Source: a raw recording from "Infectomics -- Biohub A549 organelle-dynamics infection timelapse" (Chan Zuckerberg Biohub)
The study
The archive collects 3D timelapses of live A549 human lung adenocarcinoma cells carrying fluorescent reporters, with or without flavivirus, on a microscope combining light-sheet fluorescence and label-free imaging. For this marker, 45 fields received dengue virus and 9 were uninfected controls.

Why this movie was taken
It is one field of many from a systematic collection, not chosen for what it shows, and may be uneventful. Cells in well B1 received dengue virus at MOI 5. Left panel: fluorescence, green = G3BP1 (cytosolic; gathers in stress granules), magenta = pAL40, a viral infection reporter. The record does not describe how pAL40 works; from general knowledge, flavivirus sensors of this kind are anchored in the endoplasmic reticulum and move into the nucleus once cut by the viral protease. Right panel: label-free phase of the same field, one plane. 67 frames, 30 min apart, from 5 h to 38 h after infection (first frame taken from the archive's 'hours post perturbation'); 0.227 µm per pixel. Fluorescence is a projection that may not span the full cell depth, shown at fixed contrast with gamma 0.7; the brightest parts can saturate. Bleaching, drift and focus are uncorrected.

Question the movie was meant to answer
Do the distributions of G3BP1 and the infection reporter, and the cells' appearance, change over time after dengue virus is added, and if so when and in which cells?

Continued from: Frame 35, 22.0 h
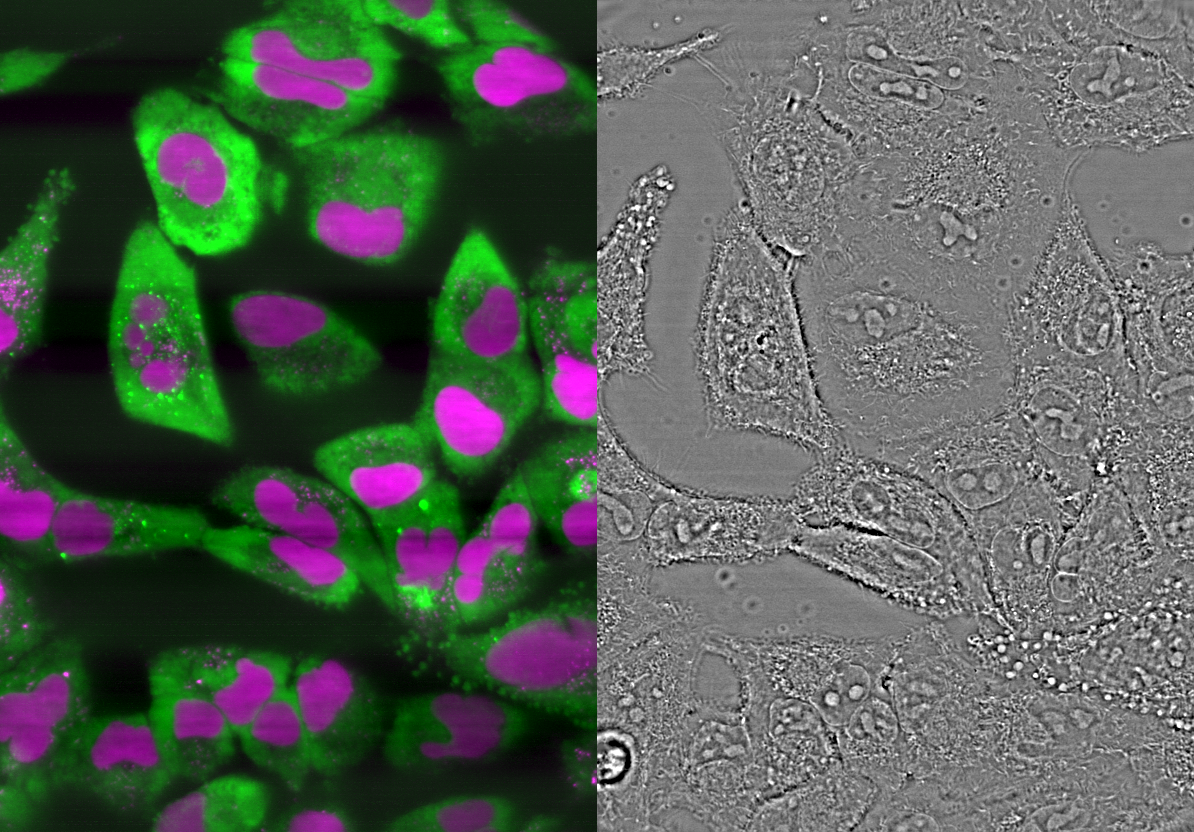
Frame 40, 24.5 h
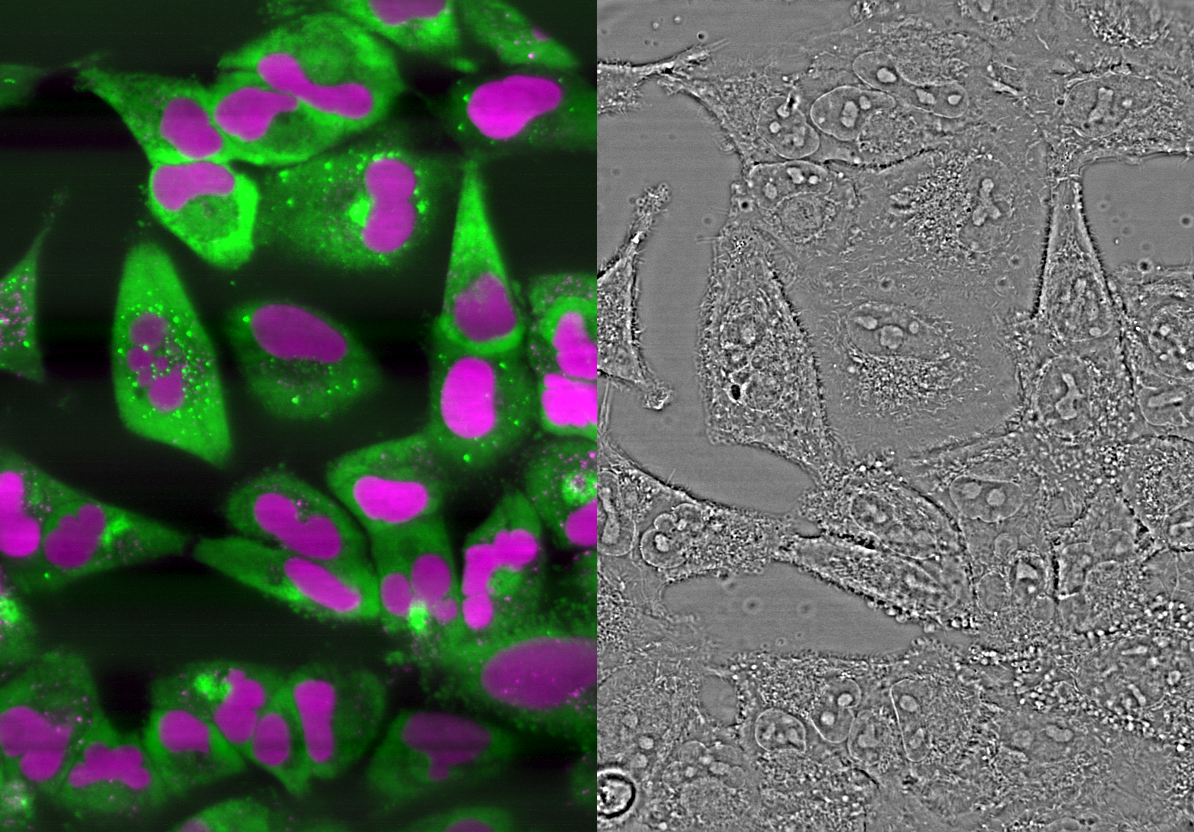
Stress granules now spread as a near-coordinated wave instead of isolated episodes. At 24.0 h small G3BP1 granules appear within one 30-min step in both flat central cells, the spread cell's daughters, in the pAL40-bright cell below the elongated one, and sparsely in the upper right cell. They persist at 24.5 h. Sisters may reach the same infection stage together, but granules in other cells could also mean a shared stress; PKR–eIF2α signalling is a plausible route for either. The multinucleate cell keeps its granules.

Perinuclear G3BP1 patches like the lobed-nucleus cell's become common by 23.0–23.5 h, in the upper flat cell, the left spindle daughter and a cell below. In the spindle daughter granules came first and a patch takes over; in the upper flat cell the patch precedes the scattered granules but forms in the hollow of a nucleus already bent for hours. Dengue gathers its ER replication compartments beside the nucleus [PMC10754076], and G3BP1 sits at Zika replication complexes [PMC6613768], so these patches may be replication sites, though no marker here shows it. The lobed-nucleus cell's nucleus now looks divided into several bodies.

The G3BP1-rich upper cell, the other member of the formerly blebbed pair, reaches metaphase at 22.5 h and divides by 23.0 h; its daughters re-import pAL40 and show no obvious granules.

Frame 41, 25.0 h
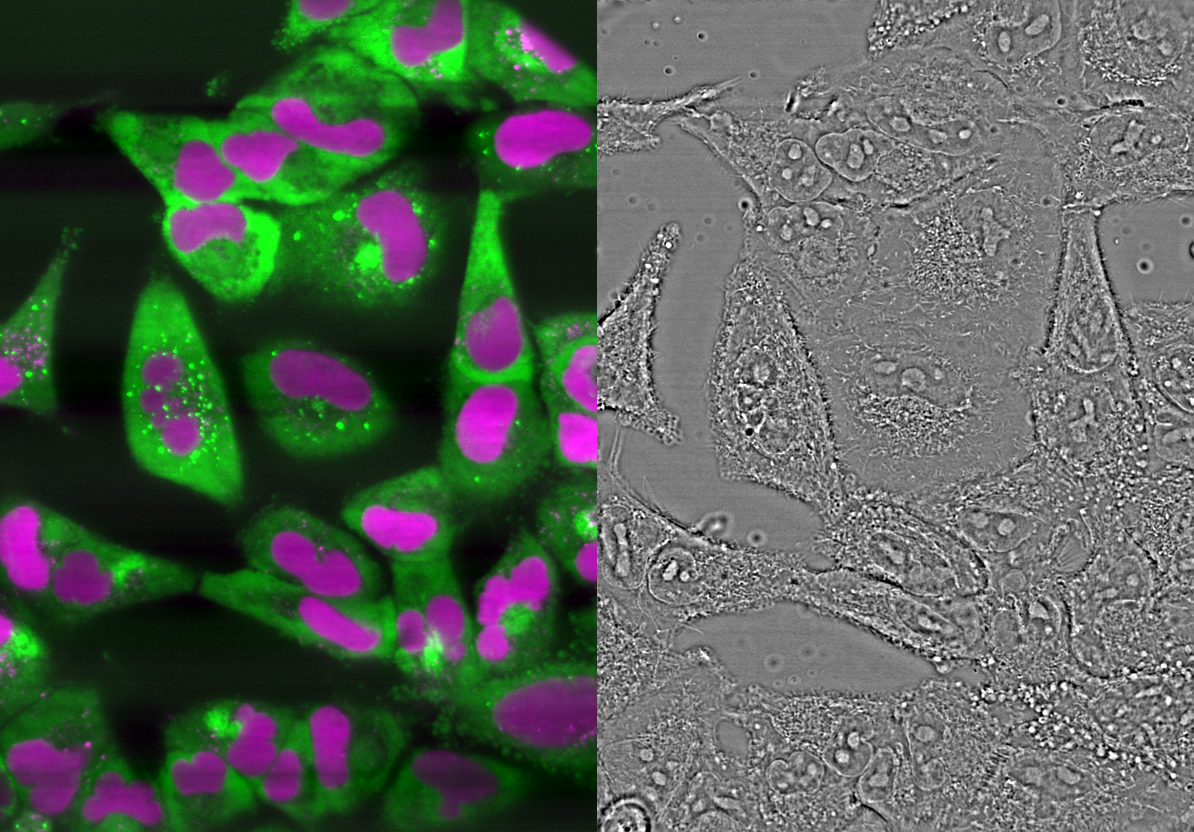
The wave of stress granules is already diverging from cell to cell. In both flat central cells the scattered G3BP1 granules become fewer and some larger, the coarsening expected as granules fuse. In the pAL40-bright cell below the elongated one only a few specks remain, so its episode is probably ending as translation restarts. The multinucleate cell keeps its many granules, and the upper right cell a few. Such unequal durations fit eIF2α control set within each cell, even if a shared stress started the wave.

The lower flat cell now seems to begin what its sister did: a faint, irregular G3BP1 patch appears beside its nucleus, which has become indented on that side. Phase shows a dense, granular organelle region there. An expanding ER replication site or a crowded Golgi–centrosome region could explain both patch and dent. Here granules came before the patch, the reverse of the upper cell, so neither structure seems to require the other first. Nuclear pAL40 is largely unchanged.

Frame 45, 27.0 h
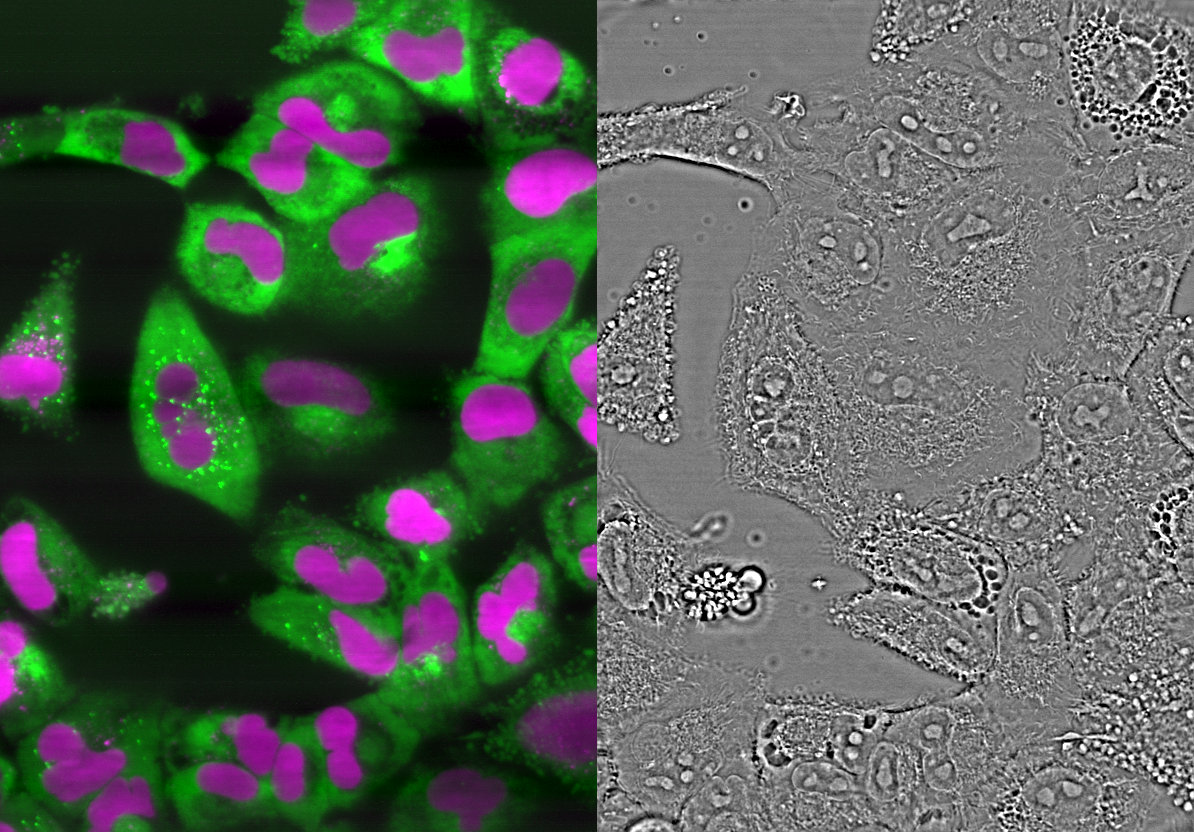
Infection or stress now kills a cell outright, the first clear death among the attached cells. The left spindle daughter, whose granules had given way to a G3BP1 patch, is spread at 25.5 h, retracts by 26.0 h, and by 26.5 h is a small blebbed body with only a remnant of nuclear signal. That speed suggests apoptosis, though no caspase marker confirms it. Its nuclear pAL40 was dim and its bright neighbour survives, so pAL40 level does not predict death either. Its sister lives on and begins its own stress response, with small G3BP1 granules from 25.5 h that persist at 27.0 h.

The flat cells' stress granules dissolve, in the lower by 26.5 h and almost completely in the upper by 27.0 h, probably as translation restarts. Their perinuclear G3BP1 patches outlast them, and the upper one compacts against the indented nucleus. This weakens my idea that the patches are clustered granules. The multinucleate cell still keeps its granules, over six hours on.

Large vacuoles crowd the upper-right cell from 26.0 h, then cells in the lower group. Swollen ER or macropinosomes could explain them; Zika virus causes extensive ER-derived vacuoles in other work [PMC6971992].

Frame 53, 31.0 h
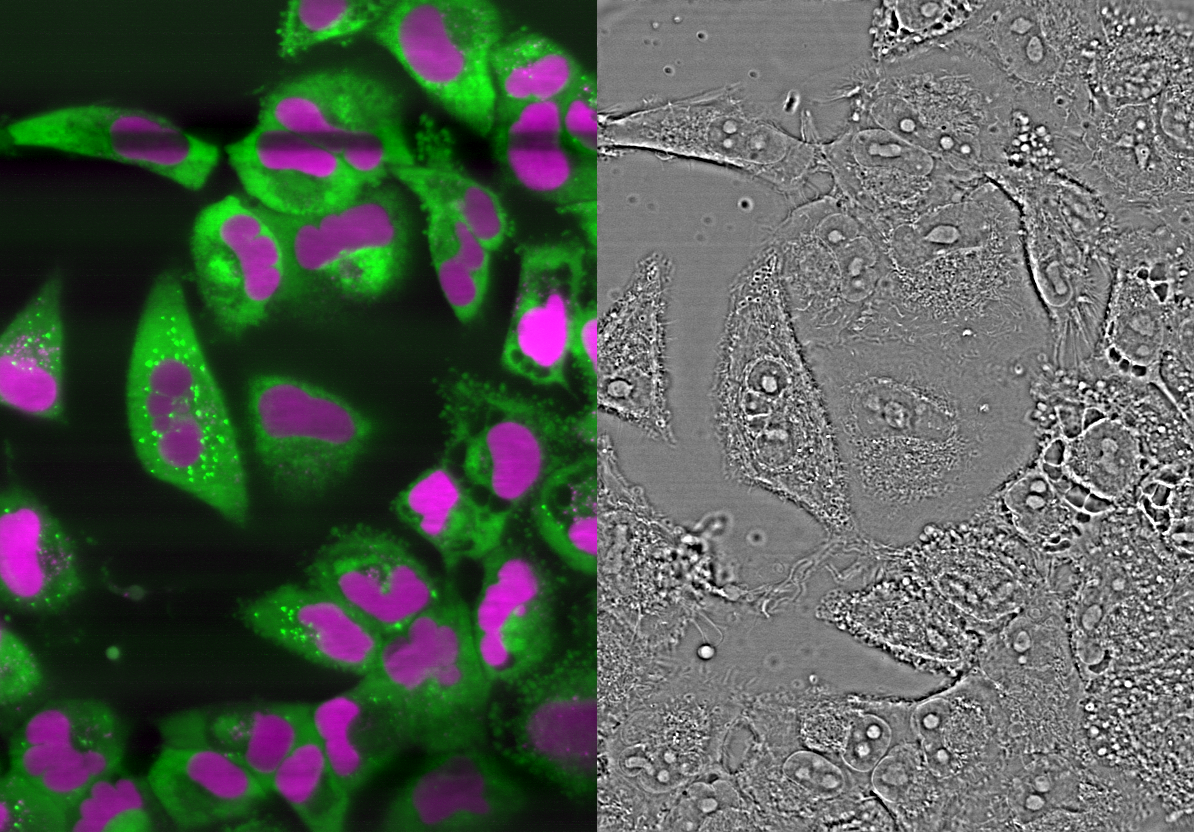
The elongated cell, survivor of three stress-granule rounds, now divides: it is round by 29.0 h and split by 29.5 h. Repeated granules and hours of nuclear pAL40 therefore did not commit it to arrest or death. Its daughters' nuclei regain pAL40 but become lobed as they lie closely apposed, suggesting uneven chromosome segregation or nuclear reassembly; whether cytokinesis completed is unclear.

Vacuolation looks dynamic, not a one-way path to death. The vacuole-filled upper-right cell loses its nuclear boundary by 28.0 h, is round by 28.5 h, and its site later holds re-formed pAL40-positive nuclei without large vacuoles, so it probably divided. Lower-group cells clear their vacuoles at different times, while right-side cells develop large ones that exclude G3BP1. This reversibility favours macropinosomes or other fluid-filled endosomes over irreversible ER damage, but no membrane marker settles it.

The pAL40-bright cell below the elongated one forms a G3BP1 patch as it fills with vacuoles. The lower flat cell's patch disperses and its nuclear dent relaxes, whereas the upper cell's patch persists but opens around dark holes. Patches are therefore reversible too. Stress granules persist in the multinucleate cell, over ten hours on, and in the surviving spindle daughter, where they coarsen by 28.5–30.5 h. The dead cell loses nearly all its fluorescence, confirming its loss.

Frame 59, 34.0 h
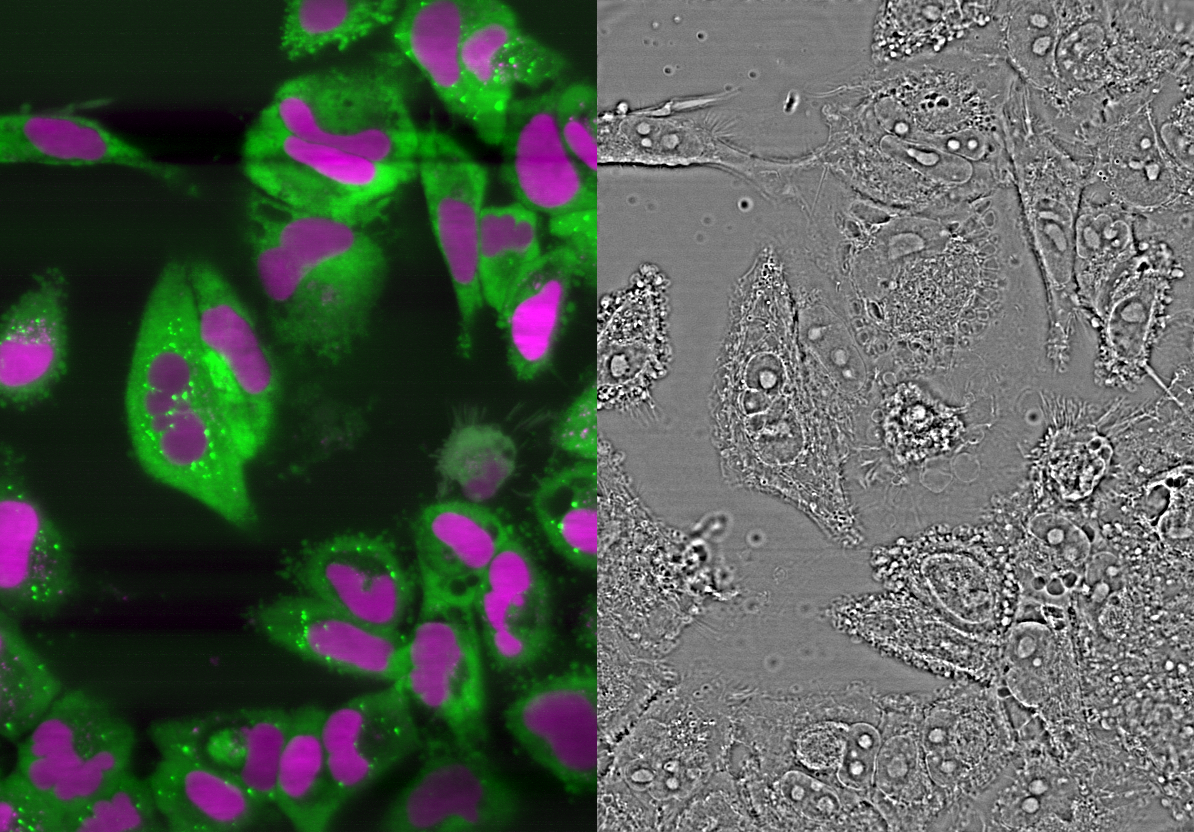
Death now takes two more cells, and the first shows its order. The lower flat cell, whose stress granules and G3BP1 patch had resolved, collapses within 30 min by 31.5 h, leaving retraction fibres and a shrunken nucleus. By 32.5 h pAL40 has spread into its cytoplasm as the nuclear barrier fails. By 33.0 h nearly all its fluorescence is gone although phase still shows a body, so its membrane probably ruptured: apoptosis followed by secondary necrosis, or a lytic death. The vacuolated, pAL40-bright cell on the right, which had shown granules at 24.0 h and still holds a G3BP1 patch, follows at 33.5 h, its reporters mixing and fading by 34.0 h. Its pAL40-bright neighbour sheds most of its vacuoles and survives, so neither vacuoles nor reporter level settles fate.

The upper flat cell's G3BP1 patch disperses as well, whereas the cell that moves against the multinucleate one keeps its patch. Granules flare briefly around 32.5 h in one daughter of the elongated cell, as if the mother's cycling continues. They begin in an upper-right cell by 33.5 h and in a blebbed lower-group cell by 34.0 h, and persist in the surviving spindle daughter and the multinucleate cell, the latter over thirteen hours on.

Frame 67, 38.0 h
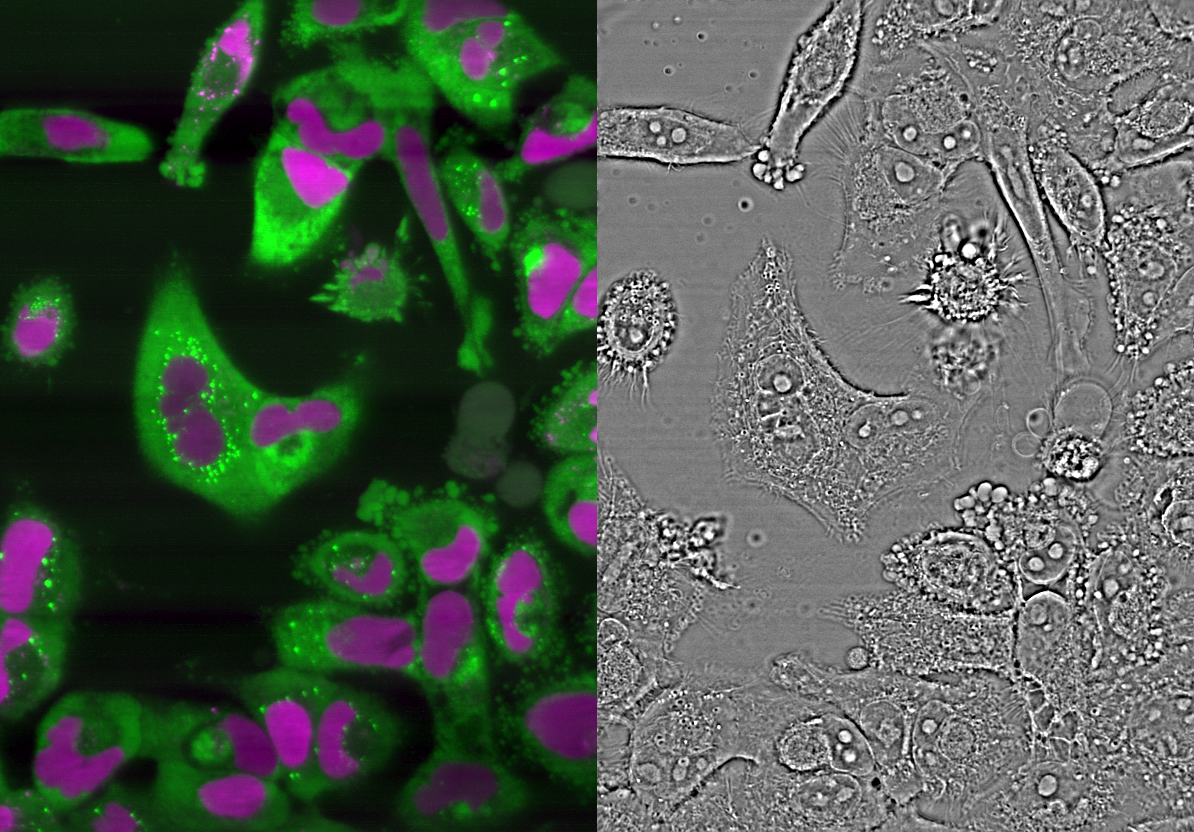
The last surviving flat central cell now dies as its sister did, about six hours later. A few small G3BP1 granules return at its edges at 36.5–37.0 h, long after its first granules and patch had resolved; by 37.5 h it is a small spiky body with a shrunken nucleus, and its nuclear pAL40 is largely lost by 38.0 h. Clearing granules had not meant recovery, and renewed stress may have preceded death. The earlier right-side casualty swells smooth, faint balloons and loses its remaining nuclear pAL40 by 37.5 h, consistent with membrane failure and secondary necrosis, though primary lysis remains possible.

In the multinucleate cell's neighbour, the G3BP1 patch opens into a ring as the nucleus becomes indented; a compact patch also persists beside a pAL40-bright nucleus at right from 35.0 h. These fit organelle remodelling, perhaps at replication sites. The multinucleate cell keeps its granules over seventeen hours on, and the surviving spindle daughter over twelve. Small granules also dot several lower-left cells, and return by 38.0 h in the elongated cell's smaller daughter. Most cells survive with nuclear pAL40, and upper-cell vacuoles clear again, so outcome remains cell-specific. Uninfected wells show no comparable nuclear pAL40, granules, patches or vacuoles, which links these changes to infection.

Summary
G3BP1 follows how these A549 cells handle stalled translation, while pAL40 probably reports dengue protease by moving from the ER into the nucleus. At 5 h G3BP1 is smooth and pAL40 is mostly punctate with dark nuclei. Nuclear pAL40 rises unevenly by 9–11.5 h and fills most nuclei by 22 h, roughly fourfold above the start, while cytoplasmic puncta thin out. Positive cells still divide, and daughters regain nuclear pAL40 quickly, probably by re-import.

Stress granules start in the elongated cell at 11.0 h, dissolve by 13.0 h, return at 14.0 h and briefly at 17.5 h; that cell then divides at 29 h. Other cells respond at their own times, with a near-coordinated wave at 24.0 h and persistence to the end in the multinucleate cell from 20.5 h and a spindle daughter from 25.5 h. PKR–eIF2α signalling is the likely cause but is unmeasured. Perinuclear G3BP1 patches form from about 20 h and are common by 23 h; vacuoles come and go from 26 h. Clear deaths begin at 26–26.5 h and continue to 38 h, yet most cells survive.

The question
Largely answered: all three readouts change. Three uninfected fields from one well kept dark nuclei (median level flat in the two measured) and showed no comparable granules, patches, vacuoles or deaths in the frames examined, whereas a second dengue well repeated the changes, so they probably follow infection. The pAL40 shift is earliest and broadest, from mostly dark nuclei at 5 h, through uneven filling at 11.5 h, to nearly every cell by 22 h. G3BP1 changes only in some cells: granules from 11.0 h in the elongated cell, from 16 h in others, at 24.0 h in several. Appearance changes latest, with vacuoles and deaths from 26 h; blebbing was present at 5 h, often reversed, and occurs in uninfected cells too. Nuclear pAL40 level predicted neither granules nor death. Without a viral antigen stain, which cells are productively infected remains inferred.

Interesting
1. G3BP1 gathers in patches beside indented nuclei, can outlast scattered granules, and can open into a ring or disperse (27, 34, 38 h). Dengue collects its ER replication compartments beside the nucleus [PMC10754076] and G3BP1 sits at Zika replication complexes [PMC6613768], so replication sites are a good candidate; a crowded Golgi–centrosome region is the alternative, and the upper flat nucleus bent hours before its patch. Staining for dsRNA, NS3, ER, Golgi and a second granule protein would separate these.

2. Granules cycle within hours in the elongated cell, flare again in its daughter, but last over seventeen hours in the multinucleate cell and over twelve in a spindle daughter. Dengue-infected liver cells formed none in other work [PMC5225315]. eIF2α control may differ, or the persistent foci may be a different condensate. I am confident of the durations, not the cause. Test with puromycin labelling, phospho-eIF2α staining, ISRIB and PKR knockout.

3. All four cells followed to death (two sisters about six hours apart, a spindle daughter and the bright right-side cell) had earlier shown both granules and a patch, but other cells with both survived. This may mark failing stress control or be coincidental; four cells prove little. Lineage tracking with caspase and membrane-integrity dyes, in infected and control wells, would test this.

